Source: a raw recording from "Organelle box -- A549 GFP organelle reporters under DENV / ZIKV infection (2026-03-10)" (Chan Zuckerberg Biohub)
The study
Live A549 human lung adenocarcinoma cells, each well carrying one GFP-tagged organelle marker, were imaged in 3D every 6 hours on a spinning-disk confocal, either uninfected (two wells) or infected with Dengue or Zika virus.

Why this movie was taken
It is one field of a systematic collection for comparing organelle markers across conditions, and was not chosen for what it shows. This well (D4) received Zika virus; 16 fields were filmed there with this marker, alongside Dengue (C4) and uninfected (A4, B4) wells. Left panel: GFP-tagged SLC3A2, a plasma membrane marker, as a maximum projection that may not span the cells' whole depth (gamma 0.7; the brightest parts can saturate). Right panel: label-free phase of the same field, one plane, reconstructed from brightfield. No channel reports which cells are infected. There are only 4 frames, at 0, 6, 12 and 18 h after the first; filming began a few hours after virus was added, and no dose is given. Scale 0.353 µm per pixel. Cells can move, divide or detach unseen between frames. Bleaching, drift and focus are uncorrected, and fields of one well may overlap.

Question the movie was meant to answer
Do the distribution and brightness of the SLC3A2 marker, and the shape and number of cells, change over 18 h in a Zika-infected well, and if so how?

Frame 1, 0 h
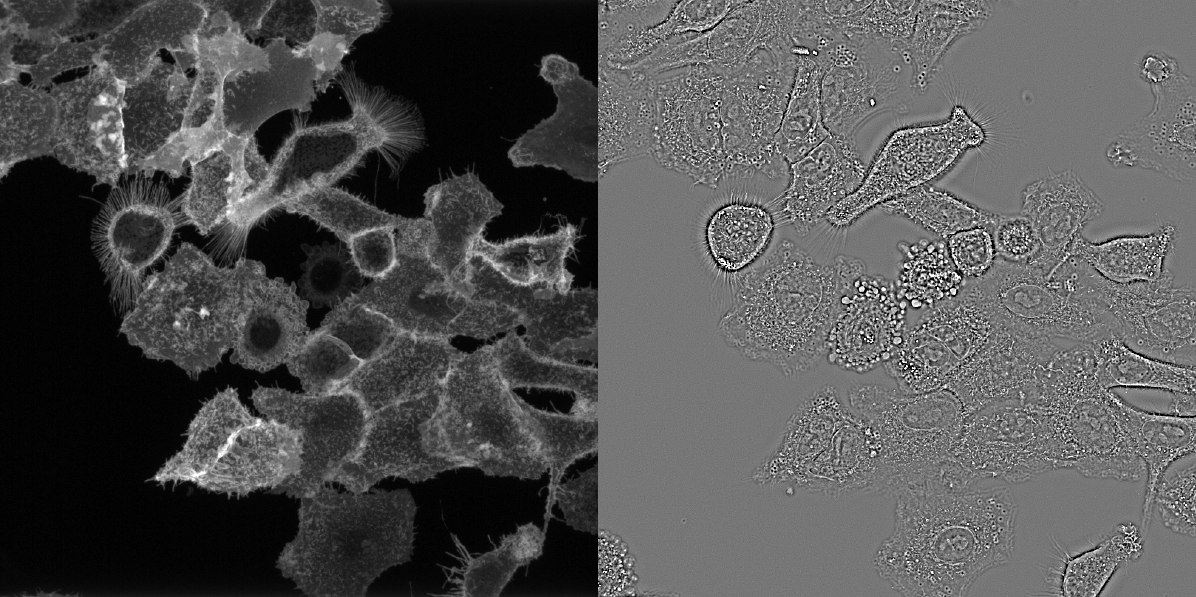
SLC3A2 (CD98 heavy chain) is a single-pass glycoprotein that carries amino acid transporters such as LAT1 to the cell surface and binds β-integrins, so it links nutrient uptake to adhesion. In these A549 cells its GFP tag outlines the plasma membrane. Zika virus is known to enter by endocytosis and replicate on ER membranes, and over a day or so it can stress or kill cells. The movie asks whether the surface marker, cell shape and cell number change meanwhile.

Most cells are still spread and attached, in islands with open substrate between them. SLC3A2 covers their surfaces, picking out short microvillus-like projections and brightening at contacts, where two membranes abut or overlap. Its level differs between neighbours. One rounded and one elongated cell carry fans of fine SLC3A2-positive fibres, probably retraction fibres left as their edges pulled in; the rounded one could be entering mitosis or losing adhesion. Two adjacent cells in the middle are blebbing: phase shows clustered vesicles, and SLC3A2 rings the blebs of one while the other is dim. They may be dying or only stressed; blebs alone do not decide it. Uninfected wells of this experiment also hold cells with such bleb collars at 0 h, so Zika cannot be named as the cause. Dark centres in tall cells may simply mean the projection misses their tops.

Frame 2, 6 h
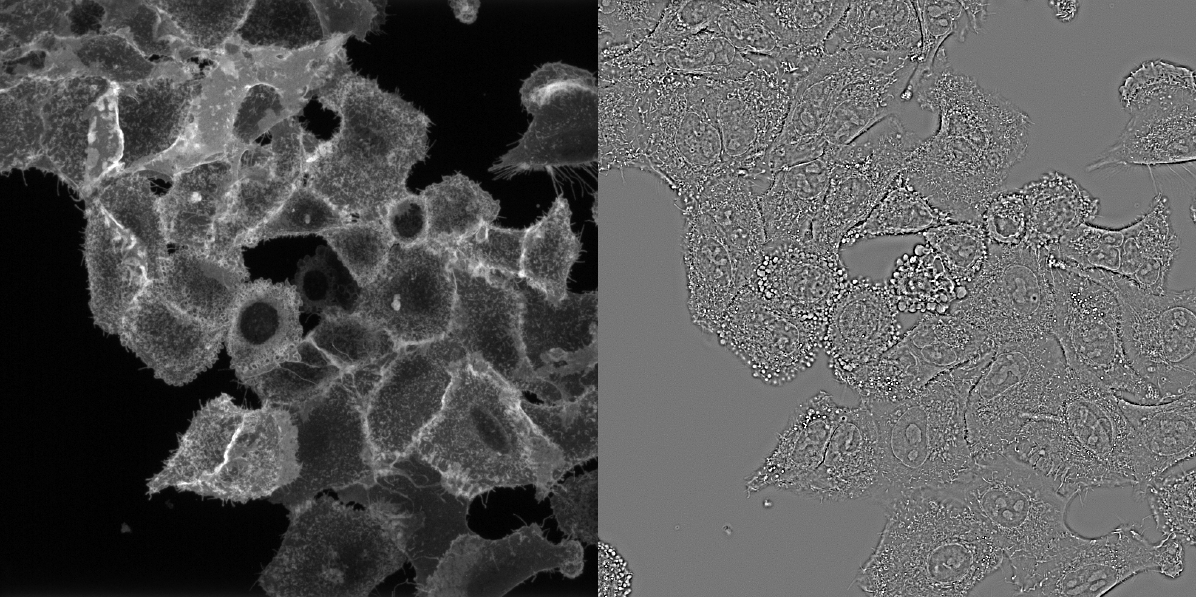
The culture is still growing and spreading while surface blebbing reaches more cells. Neither retraction-fibre cell remains. Where the rounded one stood, two flattened cells now share a bright SLC3A2-rich contact, and broad, spread cells occupy the elongated one's place. Mitosis followed by respreading along the fibres fits best, at least for the rounded cell; in other cultured cells daughters respread along retraction fibres into their mother's footprint [PMC7614879]. Migration of neighbours in the unseen 6 h could also explain it.

The two blebbing cells are still attached and still carry their blebs, which argues against apoptosis, since apoptotic blebbing usually ends in detachment or fragmentation within hours. Beside them on the free edge, two cells now abut where one broad cell lay at 0 h, perhaps by another division. These two, and another cell farther across the island, have vesicle-studded margins in phase. Around the edge pair SLC3A2 outlines small rings, so these are membrane-bounded blebs, probably where the cortex has loosened its hold on the membrane. Recent division, stress, signals from neighbours or infection could each cause this. Elsewhere SLC3A2 stays at the surface and contacts, without a clear general change in brightness.

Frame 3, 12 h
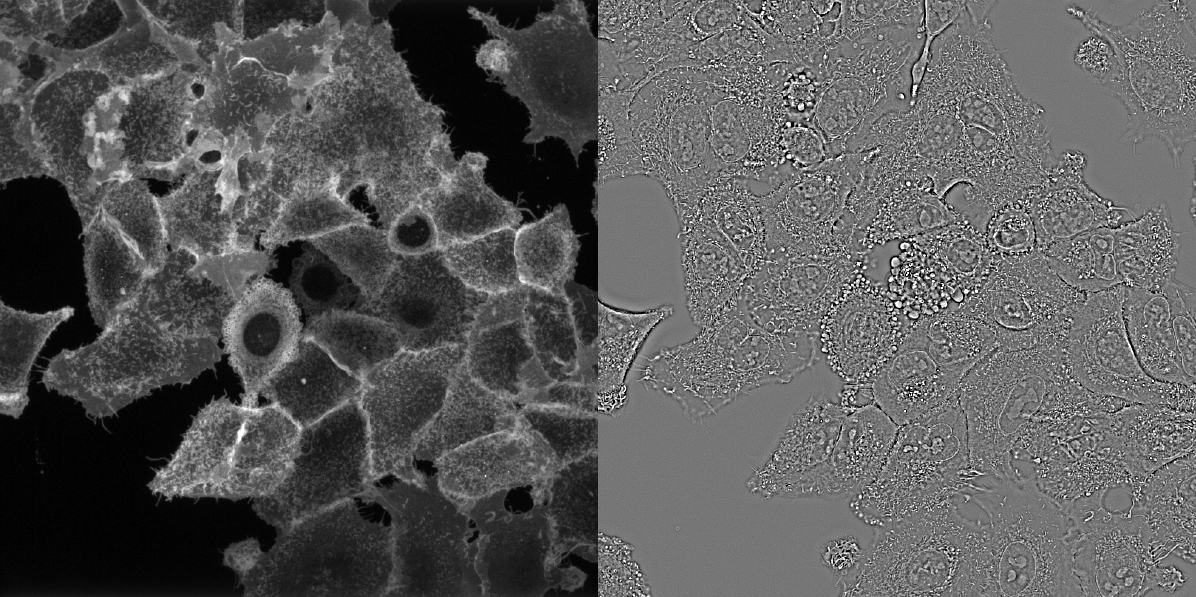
Blebbing proves reversible in some cells. The two free-edge neighbours that were vesicle-studded at 6 h have mostly lost their SLC3A2 rings, and a cell there now extends a broad, smooth lamella over open substrate, with short microvillus-like projections behind it. Probably the cortex has regained its hold on the membrane and actin-driven protrusion has resumed. The blebbing cell farther across the island has also smoothed, though its small rounded neighbour persists. Such recovery weakens progressive infection as the cause of the blebbing.

The original pair remain attached, stressed perhaps but not lost: the dim one still has large vesicles in phase, and the other a dense collar of SLC3A2-ringed blebs, about one and a half times as bright as at 0 h while cells overall have hardly changed. Membrane packed into blebs could explain that rise. Two compact, rounded bodies about 12–16 µm across, at least one thick with blebs, have newly appeared side by side within the upper island, where SLC3A2 shows dark holes. They could be dying cells, or daughters of a recent division that have yet to spread. Nearby, a very broad cell now shows three nuclei with no SLC3A2 boundary between them. A cell with retraction fibres has entered at the free edge. SLC3A2 stays at surfaces and contacts, with no clear overall loss.

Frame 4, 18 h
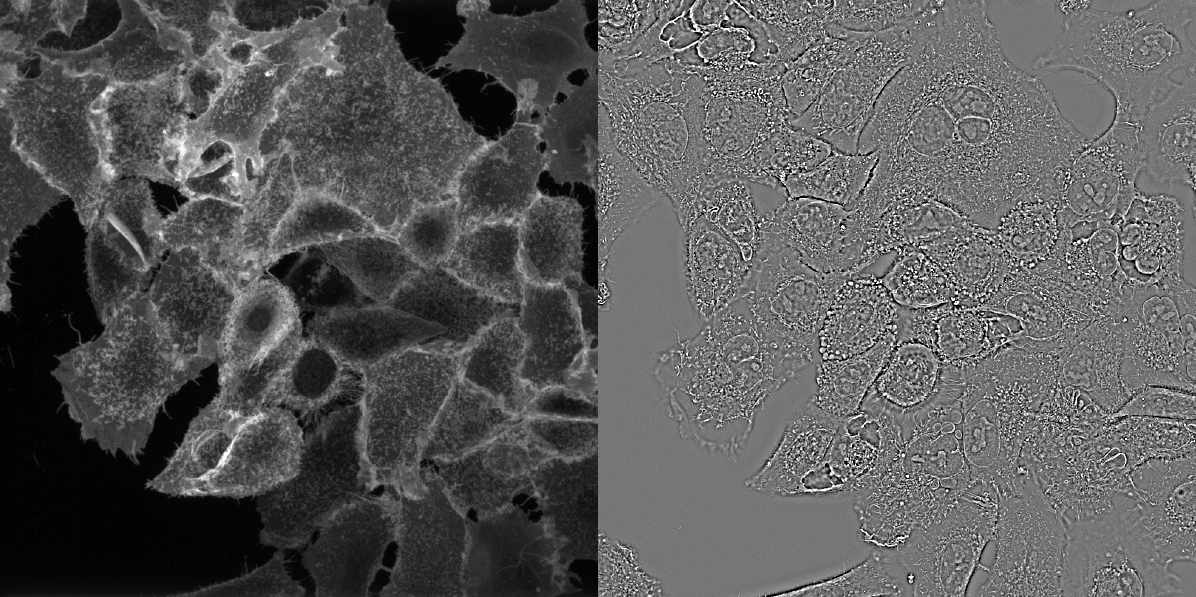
The sheet keeps spreading, and some cells develop large inclusions that look like vacuoles. The free-edge cell has pushed its lamella farther over open substrate, and at upper right cells now nearly bridge the gap between islands. The fibre-bearing cell that entered at 12 h is no longer there. In phase, the dim blebbing cell's large vesicles are gone; a compact, dim cell occupies its place. It may have recovered, or shed its blebs or been replaced unseen. Its bright partner keeps many SLC3A2 rings but is more elongated. Below them, a cell has rounded up with fine fibres at its base, entering mitosis or losing adhesion. The two rounded bodies in the upper island are gone, and flatter cells occupy both places, so respreading after division fits at least as well as death and replacement.

About five cells or cell groups now contain smooth, sharply bordered lobes in phase, absent there at 12 h. SLC3A2 does not trace most of their borders, so internal vacuoles fit better than folds of the surface. Zika can swell the ER into large vacuoles in other cells [PMC6971992]. Similar lobes occur in another field of this well and in a Dengue field, but were not found in three uninfected fields. An infection effect is therefore plausible, though unproven from so few fields. SLC3A2 itself remains at surfaces and contacts, with no obvious net cell loss.

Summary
SLC3A2 carries amino acid transporters to the cell surface and binds integrins, linking nutrient supply to adhesion. Throughout the movie it marks the A549 plasma membrane: short projections, folds, blebs and contacts. At 0 h the cells form islands with open substrate between them; one rounded and one elongated cell hold retraction fibres, and two central cells bleb. By 6 h two flattened cells sharing a bright contact occupy the rounded cell's place, consistent with division, and blebs stud the margins of nearby cells, two of which lie where one broad cell had been. By 12 h several of these margins have smoothed and one edge cell extends a lamella, so blebbing is at least partly reversible. Two rounded bodies appear in the upper island, and by 18 h flatter cells occupy their places. By then the islands nearly join, another cell has rounded up, the dim member of the blebbing pair no longer shows large vesicles, and vacuole-like lobes appear in about five cells or cell groups. Division, reversible blebbing and late vacuole-like change accompany continued spreading.

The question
Partly answered. SLC3A2 stays at surfaces and contacts in all four frames, with no obvious move to internal compartments. Its mean level over cells rises about 13% by 6 h and returns to its starting value by 18 h, within the range of drift seen in uninfected fields. Locally, the collar of the bright blebbing cell brightens about 1.7-fold over 18 h. Shape changes clearly, through rounding, blebbing, smoothing and spreading. Cells cover about 60% of the field at 0 h and 81% at 18 h, without obvious net loss; three uninfected fields gain similar ground (about 41–46% to 64–67%), so Zika does not visibly stop spreading here. Migration across the field edges and overlap prevent a firm count. Retraction-fibre rounding and bleb collars also occur in uninfected wells. The lobes at 18 h are the one candidate infection effect: they recur in another Zika field and a Dengue field but were not found in three uninfected fields. Nothing here identifies infected cells, so this remains a correlation in few fields.

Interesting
1. A very broad cell in the upper island holds three nuclei at 12 and 18 h, with no SLC3A2 boundary visible between them. It could reflect failed cytokinesis or fusion; CD98 was first named a fusion regulator in another virus infection [PMC10562705]. Multinucleation is likely, its cause unknown. Nuclear and membrane stacks every few minutes, with counts in control wells, would test this.

2. The bright pair at the lower free edge keeps its position and SLC3A2-rich contact for 18 h while neighbours rearrange. At 18 h one of them contains smooth lobes, absent at 12 h, and a curved SLC3A2 fold lies apart from these, in its partner. Swollen ER vacuoles, as Zika causes in other cells [PMC6971992], seem likelier than surface folding, with moderate confidence. ER and viral envelope labels with a fluid tracer would separate these.

3. The central blebbing pair survives to at least 12 h, and its bright member to 18 h, which argues against rapid apoptosis in that cell. Weak membrane–cortex attachment is my guess. Caspase, viral antigen, actin and phospho-ezrin imaging would test it.

